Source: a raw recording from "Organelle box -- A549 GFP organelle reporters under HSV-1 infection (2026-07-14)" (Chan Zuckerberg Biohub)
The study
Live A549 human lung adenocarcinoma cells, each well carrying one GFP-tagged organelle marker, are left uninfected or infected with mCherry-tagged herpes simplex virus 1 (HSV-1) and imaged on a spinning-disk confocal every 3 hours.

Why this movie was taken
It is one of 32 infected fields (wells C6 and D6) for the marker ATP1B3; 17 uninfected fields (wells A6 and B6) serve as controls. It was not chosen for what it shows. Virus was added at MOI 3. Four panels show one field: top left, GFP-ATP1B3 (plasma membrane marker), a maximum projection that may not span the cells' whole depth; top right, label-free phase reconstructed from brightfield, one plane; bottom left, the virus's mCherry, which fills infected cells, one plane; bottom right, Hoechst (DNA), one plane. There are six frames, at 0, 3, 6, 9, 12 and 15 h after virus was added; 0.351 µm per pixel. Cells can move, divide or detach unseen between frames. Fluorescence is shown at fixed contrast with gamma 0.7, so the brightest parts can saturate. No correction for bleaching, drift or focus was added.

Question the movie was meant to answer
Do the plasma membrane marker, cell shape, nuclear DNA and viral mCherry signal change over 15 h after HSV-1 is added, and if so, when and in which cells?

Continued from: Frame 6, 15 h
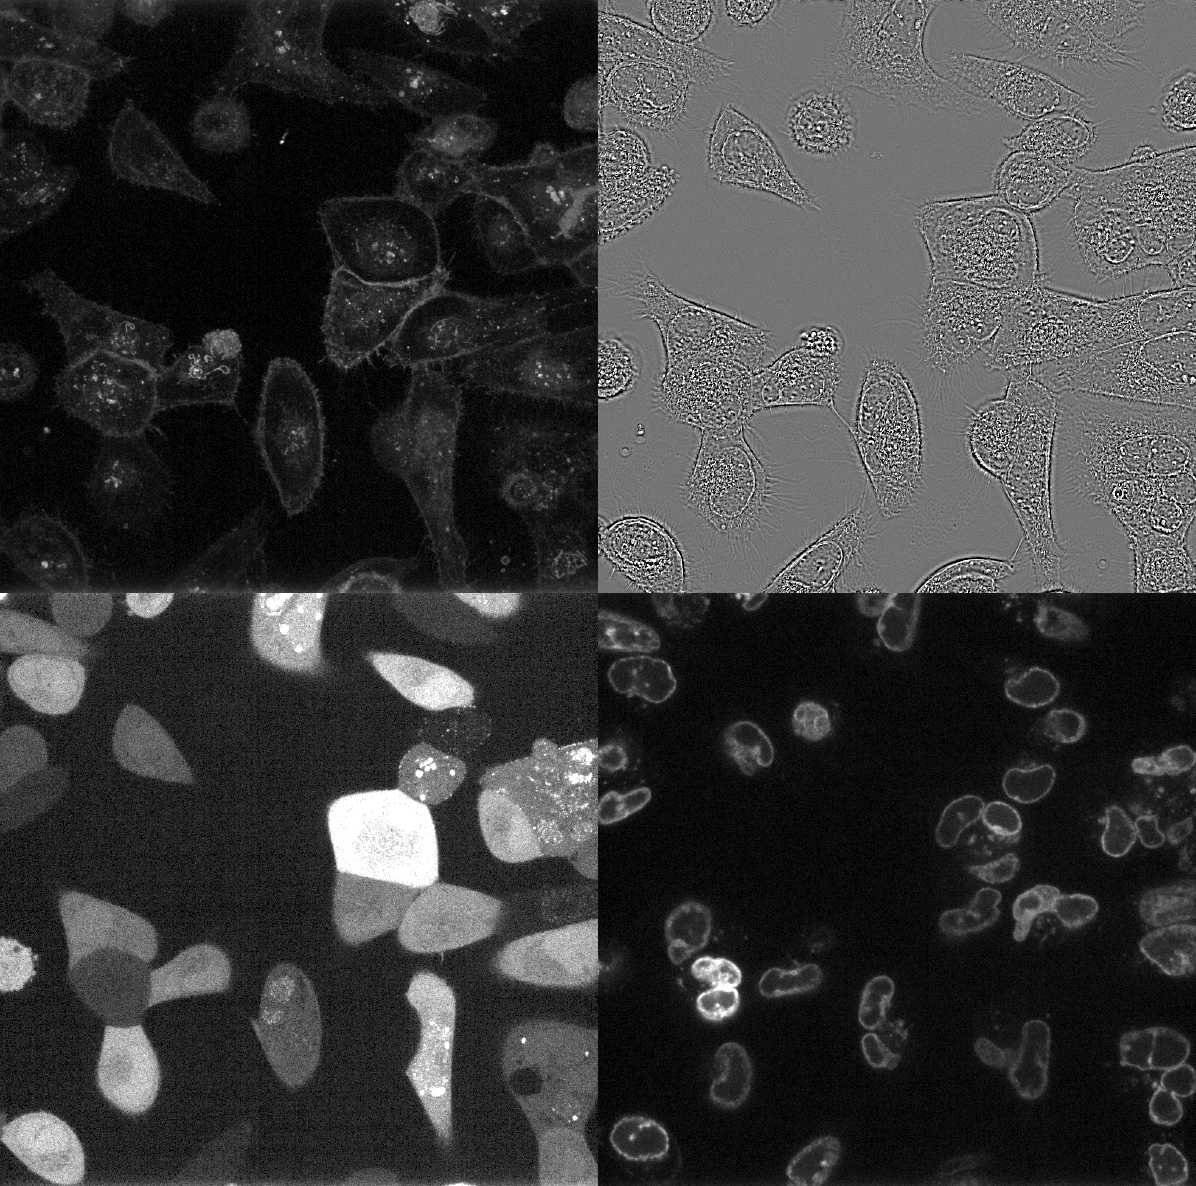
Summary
HSV-1 turns a joined A549 epithelium into separated cells expressing viral genes. GFP-ATP1B3, a sodium pump subunit, marks the cell surfaces and shows the sheet coming apart while the marker itself fades. At 0 h cells line a gap with continuous membrane borders. By 3 h, before any mCherry, some have migrated or contracted, leaving probable retraction fibres. At 6 h about six cells are faintly positive; about fourteen are positive at 9 h and about twenty-five at 12 h. Nearly all are positive at 15 h, probably through unequal viral dose, staggered expression and perhaps secondary spread.

Cells meanwhile become compact, spindle-shaped or spiky, and many contacts open, whereas uninfected sheets fill their gaps. From 6–9 h hollow, rim-bright nuclei multiply, as expected when replication compartments enlarge and push chromatin outward (PMC6832731), though the compartments themselves are unlabelled. Some contacts seem to fuse, while others stay sharp. Most cells remain attached at 15 h, so infection reorganises them without widespread detachment.

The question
Largely answered for when the changes occur, less so for their causes. mCherry is absent at 0–3 h, first detected at 6 h, then stronger and more widespread through 15 h. ATP1B3 keeps outlining cells but falls by about a fifth at 3 h, over 40% at 6 h and nearly 80% at 15 h. Two other infected fields lose 70–80% by 15 h, while three uninfected fields lose only 4–12%, so bleaching alone is an unlikely cause. Host shutoff (known to start early, PMC7925104) or membrane turnover could explain it. The fade begins before strong reporter and includes reporter-dark cells, so mCherry is a late marker of infection here. Perinuclear puncta stand out from 9 h mainly because the surface fades faster. The rim-to-centre ratio of nuclear DNA rises from about 0.7 at 0 h to about 1.0 at 6 h and 1.4–1.6 at 12–15 h, but stays below 0.9 in the uninfected fields, although focus contributes. Sheet separation and hollow nuclei are therefore tied to infection. In single cells the order varies: one rounds by 3 h, before its reporter, and another rounds by 12 h yet stays dark.

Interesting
1. Selective fusion. Two cells below the gap have a border and an mCherry step at 12 h but share one outline and mCherry at 15 h; a trinucleate body appears by 9 h where separate cells lay at 6 h. Viral glycoproteins gB, gD and gH/gL, which suffice for cell fusion (PMC10892784), may fuse certain contacts. Moderately sure, since overlap is possible. Test with minute-scale 3D imaging, mixed cytoplasmic labels and gB- or gH-null virus.

2. Two reporter patterns. A cell above the trinucleate body has fine mCherry puncta at 6 h, when it is only just positive, and coarse ones at 9 h, with dimmer diffuse signal than that body at 12–15 h; a right-edge cell has puncta from 9 h and many by 15 h. Puncta could be assembly sites, lysosomal reporter or aggregates. Sure of the pattern, unsure of its identity. Test with capsid and LAMP1 staining, or correlative electron microscopy.

3. Late reporter with bright DNA. One cell keeps two very bright nuclei from 9 to 15 h, and two bright nuclei already lie there at 6 h. It stays attached and turns only faintly positive at 15 h, while its neighbours express strongly. Compacted chromatin or a dying cell might limit expression, or it may simply have been infected late. Low confidence, one cell. Test with ICP4 and cleaved-caspase-3 staining, and by tracking many such cells.

